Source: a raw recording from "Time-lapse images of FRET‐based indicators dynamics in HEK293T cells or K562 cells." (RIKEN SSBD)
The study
Clustered protocadherins are cell-surface adhesion proteins involved in neuronal self-recognition. The collection tests FRET indicators of their binding between cells by acceptor photobleaching, comparing original with optimized linkers and matched with mismatched protocadherin pairs.

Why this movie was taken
It is one of several recordings of a matched pair with optimized linkers. Two separately transfected live human HEK293T populations were mixed and imaged 24 h later. Both express a mouse γB2 chimera with EC2-EC3 from γA3, lacking the intracellular domain: one with donor mTurquoise2 in EC1, the other with acceptor Venus in EC5. Top, cyan: donor (405 nm excitation). Bottom, yellow: acceptor excited directly at 515 nm, not a FRET channel. Both panels show the same 27.6 x 7.2 µm field around a cell-cell contact, single confocal plane, 0.046 µm per displayed pixel. 60 frames, about 1.04 s apart, 0 to 61.4 s. Between frames 10 (9.3 s) and 11 (10.5 s), a brief full-power 515 nm pulse was aimed at an undrawn 2.8 µm circle, centred 53% from the left and 42% from the top of each panel, to bleach Venus. Images are lightly smoothed and enlarged 3x; contrast is fixed per channel, without drift or fading correction. The brightest donor pixels saturate. Temperature is unknown.

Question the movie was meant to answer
How do donor and acceptor signals behave at the targeted spot and elsewhere along the contact, before and after the pulse?

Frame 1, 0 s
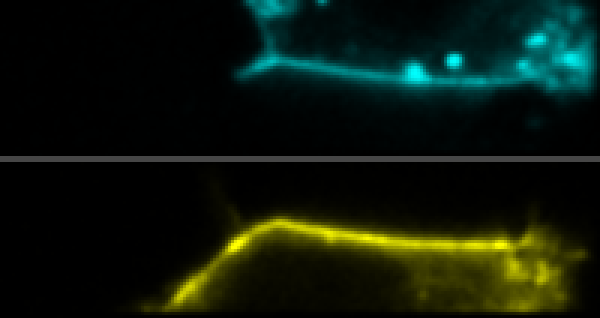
Two HEK293T cells meet along a shared border, each carrying one half of an adhesion pair. Clustered protocadherins are known to bind between cells as antiparallel dimers through EC1-EC4, with EC2-EC3 largely setting partner choice. Because both chimeras carry γA3 EC2-EC3, they should match. Antiparallel binding would bring mTurquoise2 in one cell's EC1 near Venus in the other cell's EC5, so excited donor could pass energy to Venus and emit less.

The contact is already established before the pulse. Donor and acceptor trace the same gently bent line, with the donor cell above and the acceptor cell below. Venus also continues down the acceptor cell's edge beyond the donor cell, so this protein is not confined to the junction, and that stretch probably holds molecules without a donor partner. The donor cell has very bright puncta in and beside the contact, probably secretory or endocytic vesicles, which could confuse donor readings there.

Colocalization at this resolution shows apposed membranes, not binding. The test is to destroy Venus on a short stretch of contact, left of the puncta: if donors there are transferring energy, mTurquoise2 should brighten locally, while Venus recovery would report replacement by mobile molecules.

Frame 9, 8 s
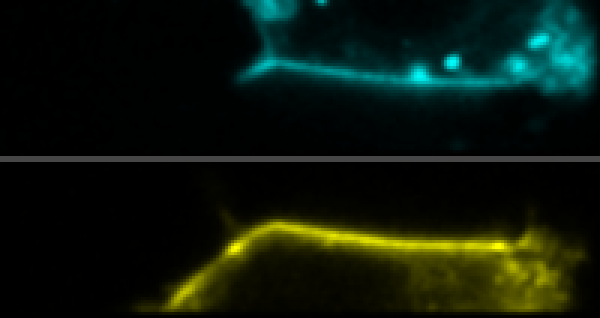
The contact holds steady before the pulse, so this interval provides the baseline. mTurquoise2 and Venus stay in continuous, matching lines, and neither develops a local gap or bright patch in the stretch to be bleached. A steady line doesn't mean the molecules are still: they could diffuse or exchange partners without changing the average signal, and only the bleach can reveal that. Venus already fades unevenly: about 6% along the contact but 10-18% on the free edge. Imaging fade alone should treat both alike, so the free edge is probably also leaving focus or losing protein.

The moving parts are the donor cell's vesicles. The punctum on the contact becomes more compact and shifts by roughly a quarter of a micrometre, while those in the bright cluster at the far end of the contact jostle and change shape. This is probably confined cytoskeleton-linked or random motion; none clearly fuses with the membrane or enters the target. Faint donor-channel spots inside the acceptor cell could be autofluorescent lysosomes or internalized donor protein; these images can't distinguish them.

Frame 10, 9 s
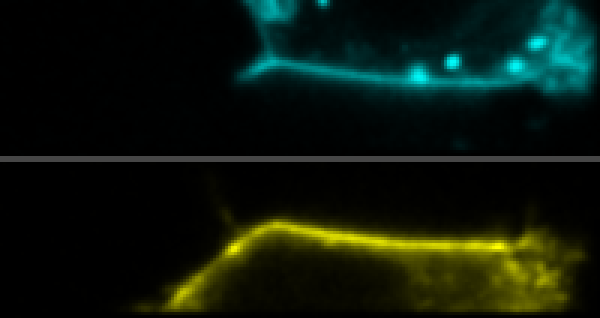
The junction does not visibly change in this last frame before the bleach. mTurquoise2 and Venus still run unbroken through the stretch about to be hit, and the Venus-only free edge looks the same. A local change here in the next frame could therefore be tied to the pulse rather than to a trend already under way. The steady signal still can't tell bound pairs from unbound neighbours.

Only the donor cell's vesicles change. Near the far end of the contact, two of them become rounder and shift by roughly 0.15 µm in a second, one sharpening as it does so, while the membrane-rich area beside them rearranges. Such small steps suggest jostling in a crowded cytoplasm rather than sustained motor-driven transport, and the sharpening could simply mean the vesicle moved into the focal plane. The punctum on the contact stays about 3 µm outside the target, so it shouldn't contaminate the donor reading if it remains there.

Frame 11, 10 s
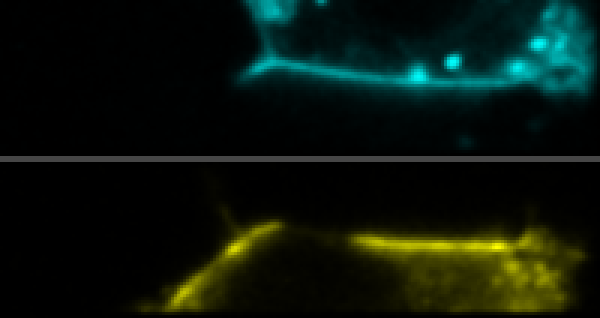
The pulse destroys Venus fluorescence along about 3.4 µm of the acceptor cell's membrane, and the donor cell's mTurquoise2 there brightens at once, as expected if bound partners had been transferring energy. About 10% of the Venus remains in the gap. mTurquoise2 stays continuous across it and is already about 8% above its pre-pulse level, well beyond its 1-2% frame-to-frame scatter. The next stretch of contact toward the free edge does not brighten. The cells therefore haven't separated: the proteins are probably still in place, with Venus simply unable to absorb or emit.

Dequenching needs no protein movement, so an immediate, local gain fits FRET. In cyan proteins such as Cerulean, yellow-exciting light can itself raise emission by 10-15% (PMC3072413), but an equally deep bleach of a mismatched pair in this collection gives donor only about 2-4%, which argues against that here.

The gap's edges are fairly sharp, so unbleached Venus has not refilled it within about a second. Venus just outside also drops abruptly, by about 40% toward the free edge and 20% on the other side, too fast for slow exchange and so probably stray pulse light.

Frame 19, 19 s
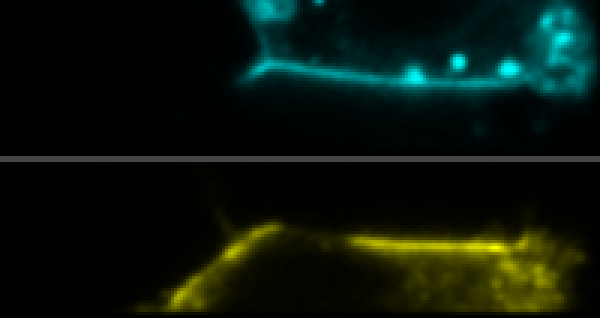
Unbleached Venus barely re-enters the target for about 9 s after the pulse, so the acceptor chimeras in this contact exchange slowly. Allowing for fading, Venus there rises only from about 8% to 13% of its starting level, mostly within the first 2-3 s. The edge toward the free side stays put, while the opposite edge creeps inward by about 0.3 µm. A freely diffusing membrane protein (roughly 0.1 µm²/s or faster in other cells) should have refilled about a quarter of the stretch. Because the chimera lacks its intracellular domain, extracellular arrays may hold it: γB4 lacking that domain packs into ordered zigzag rows between HEK293 cells (PMC11830823). Slow exchange doesn't prove trans pairing, however, because Venus is retained similarly in a mismatched contact of this collection.

The donor cell's mTurquoise2 holds its gain at the target, about 10% above baseline, as expected if the bleached acceptors stay beside the same donors. Venus dims modestly on the free edge and inside the acceptor cell.

Donor vesicles keep jostling: one draws about 0.4 µm away from the far cluster, while another moves into it. None enters the target.

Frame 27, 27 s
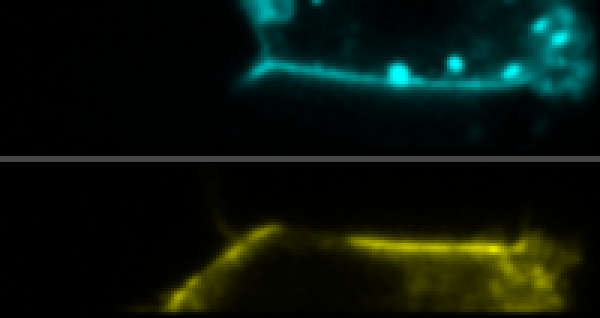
Acceptor chimeras remain largely locked in place, and the donor gain persists with them. About 17 s after the pulse, the bleached stretch holds only about 15% of its Venus after allowing for fading, and both edges stay where they were at 19 s. Free diffusion at 0.1 µm²/s would by now have carried molecules nearly 2 µm, enough to fill much of the gap, so this strengthens the case for slow exchange without identifying what holds them. The donor cell's mTurquoise2 there stays about 10% above baseline, a stable step rather than a flicker, as dequenching predicts while few working acceptors return.

The donor cell's contact-associated punctum, stationary until about 24 s, starts to slide as it becomes larger and brighter, moving about 0.7 µm along the contact toward the target within roughly 3 s. That pause-then-run suggests motor-driven transport, unlike the earlier jostling, though a brighter vesicle entering the focal plane beside it could look similar. It remains about 2.3 µm outside the target, but its approach makes nearby contact a poor donor reference.

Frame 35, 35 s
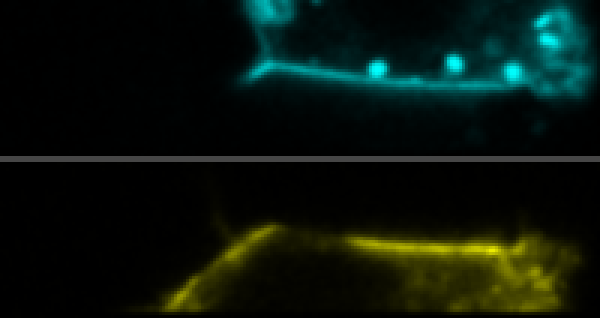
The donor cell's vesicle keeps travelling beside the contact toward the bleached stretch, covering about 1 µm in 8 s, fastest in the first 4 s. Its continued one-way progress makes transport more likely than a focus effect. At about 0.1 µm/s it is slower than typical sustained microtubule transport, so intermittent motor pulling or cortical actin may be involved. The vesicle becomes more compact and draws slightly inward from the membrane, with no sign of fusion, while a small mTurquoise2 patch stays behind on the contact. Its centre is now about 1.3 µm from the target. A faint donor spot just inside the membrane within the target comes and goes, as it has since before the pulse. It covers too little of the stretch to account for the donor gain.

The acceptor chimeras still barely exchange: 25 s after the pulse, the gap holds about 18% of its Venus after allowing for fading, with both edges unmoved over this interval. Remaining Venus dims gradually along the contact and faster on the free edge. mTurquoise2 at the target shows no new change and keeps its roughly 10% gain.

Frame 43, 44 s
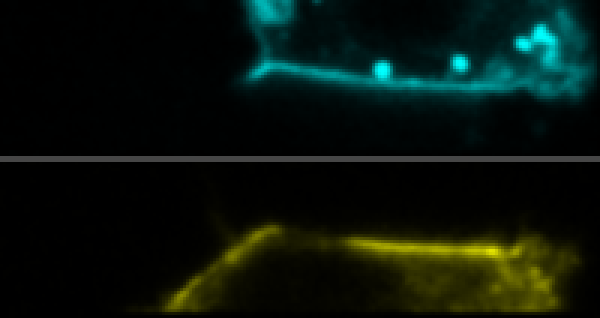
The donor cell's vesicle stops advancing on the bleached stretch and backs away. It holds position for several seconds, then retreats about 0.4 µm from about 40 s, ending roughly 1.5 µm outside the target. This weakens the earlier case for sustained one-way transport; intermittent, bidirectional motor pulling or a loose cortical tether now seems more likely. The small mTurquoise2 patch it left stays on the contact, so it probably belongs to the membrane.

Nearer the far cluster, another vesicle dims sharply between 36 and 39 s, leaving a faint spot, while a separate small vesicle brightens deeper in the cytoplasm at 39-40 s and then fades. Without a clear flare along the adjoining membrane, leaving focus is likelier than fusion, though fusion can't be excluded. The faint spot inside the target is no longer distinct by 44 s.

About 34 s after the pulse, acceptor chimeras still have not refilled the gap: Venus there is about 20% of its start after allowing for fading, and both edges hold. mTurquoise2 across the gap remains about 9% above its pre-pulse level, even with the faint spot gone, so that spot does not explain the gain.

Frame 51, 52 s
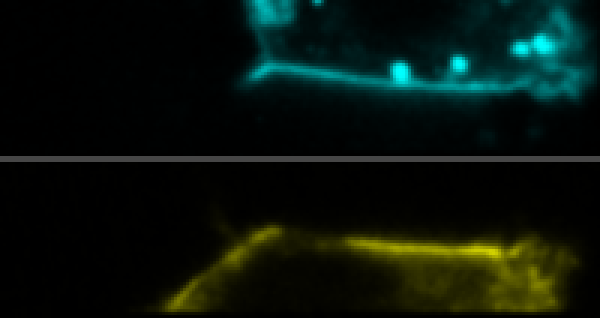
The donor cell's vesicle continues its retreat along the contact, away from the bleached stretch, now faster. It looks larger and settles closer to the membrane at about 45 s, moves roughly 0.6 µm over the next two seconds, then creeps only another 0.2 µm, ending about 2.4 µm outside the target. Its earlier run also sped up as it enlarged beside the membrane, so motors may engage better there, though overlap with the bright membrane, a focus shift or saturation could exaggerate its size. These opposing runs favour bidirectional motor transport over a loose tether. The vesicle stays bright against the membrane, so it hasn't visibly fused.

In the far cluster, donor vesicles overlap into one elongated body and resolve as two again by 52 s, which is probably crowding rather than fusion and fission.

Acceptor chimeras remain retained about 42 s after the pulse: Venus in the gap is about 22% of its start after allowing for fading. The donor gain eases to about 7%. Contact beside the target on the vesicle side also dims by several percent, so focus or fading is a likelier cause than requenching by so little returning Venus.

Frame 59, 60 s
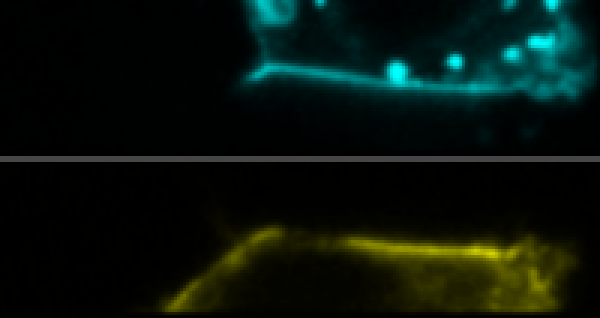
The acceptor chimeras remain retained almost to the end of the recording. About 50 s after the pulse, Venus in the gap has reached only about 22% of its start after allowing for fading. The edge toward the free side has not moved, while the opposite one has crept inward about 0.4 µm in all. That fits movement at roughly 0.01 µm²/s or slower; diffusion at 0.1 µm²/s would have refilled nearly half the stretch. An adhesive array could cause this, but similar retention in a mismatched contact of this collection means it can't be assigned to γA3 matching. The donor cell's mTurquoise2 over the gap falls to about 4% above its pre-pulse level, alongside dimmer vesicle-side contact, so fading or focus now obscures much of the gain.

The donor cell's contact vesicle has paused, drifting only about 0.15 µm back toward the target. Another vesicle moves nearly 0.5 µm out of the far cluster. Near that end of the contact, a small mTurquoise2 spot appears beside the membrane at 56–57 s and is gone by 59 s. It leaves no flare along the membrane, so a vesicle crossing the focal plane is likelier than fusion.

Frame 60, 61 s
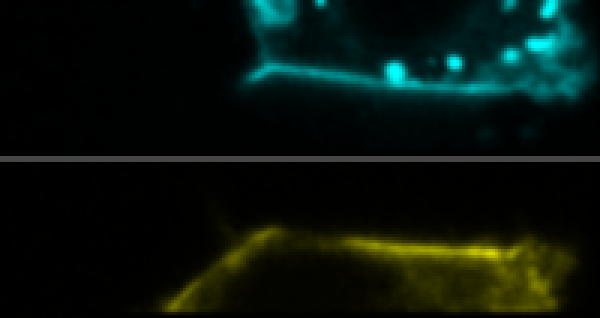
The contact ends the recording with its acceptor chimeras still mostly unexchanged. After about 51 s, Venus in the bleached stretch is only about 23% of its start even after allowing for fading, up from 8% just after the pulse. The donor cell's mTurquoise2 line runs unbroken across it. The chimera's retention is clear, although its cause remains open.

The donor's immediate gain is the movie's evidence for binding. mTurquoise2 rose about 10% at the target and stayed near that level for over 30 s. With about 90% of Venus bleached, that implies an average transfer efficiency near 10%, diluted by any unpaired donors. In this last frame the target is only about 2% above baseline, within noise of the preceding decline, so the late signal alone would hide the gain.

The donor cell's vesicles shift by only about 0.1 µm, within their usual jostling, and the contact vesicle stays over 2 µm outside the target. A faint spot appears between it and its neighbour, possibly a small vesicle entering focus, but one frame cannot establish that.

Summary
Two HEK293T cells carry matched γA3-specific chimeras on apposed membranes, the donor cell with mTurquoise2 and the acceptor cell with Venus. Antiparallel trans binding should bring the two fluorophores close enough for energy transfer. From 0 to 9.3 s both proteins line the contact continuously, while Venus also covers the acceptor cell's free edge.

The pulse, first seen at 10.5 s, destroys about 90% of Venus along about 3.4 µm of contact. mTurquoise2 there rises at once, by about 8% and then 10%, and holds until about 45 s. This local step fits dequenching of bound partners. Over 51 s Venus in the gap climbs only from about 8% to 23% of its start after allowing for fading, and one edge creeps about 0.4 µm. The acceptor chimeras therefore exchange slowly; extracellular arrays may hold them, though this is unproven.

Meanwhile a donor vesicle runs along the contact toward the target (about 25–38 s), pauses, then retreats from about 40 s, fastest at 45–47 s. No vesicle clearly fuses with the membrane.

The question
The movie largely answers this. Venus is continuous at 0–9 s, nearly gone from the target at 10 s, and still mostly absent at 61 s. Just outside the target it drops at once by 20–40%, probably from stray pulse light. By the end it falls to about 75% on the distant contact and 40% on the free edge.

mTurquoise2 rises about 10% at the target, while the contact toward the free edge stays near its starting level. The gain shrinks to about 4% after 52 s, when vesicle-side contact is also dimmer. Two other matched recordings gain about 15% and 24%; the better of two mismatched recordings gains only 2–4% under a similar bleach (the other has too little donor at its target). FRET from matched binding is therefore the best reading, with an efficiency near 10%. Specificity rests on those few recordings, not on this movie, and donor-only cells are still needed to exclude photoactivation, seen in other cyan proteins (PMC3072413).

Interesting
1. Acceptor chimeras exchange slowly at the contact, while Venus on the free edge dims more. I am confident of both, but the faster dimming began before the pulse, so focus or loss of protein could explain it. Slow exchange also occurs in a mismatched contact, so cis assembly may suffice. Bleach equal lengths of free edge and contact, and compare cis-interface mutants or calcium removal.

2. A donor vesicle looks larger during the fast parts of two opposite runs along the contact. It may be engaging motors or tracks on the cell cortex. The reversal is clear, but the enlargement could come from focus or overlap with the membrane. Use fast volumetric imaging with labelled microtubules, then nocodazole or latrunculin.

3. The donor cell has bright puncta, whereas the acceptor cell shows mainly diffuse or patchy internal Venus. The puncta could be acidic endolysosomes, where acid-tolerant mTurquoise2 shines but Venus would be quenched. This is speculative, as expression or trafficking may differ. Swap the fluorophores, stain with LysoTracker, or neutralize with bafilomycin.

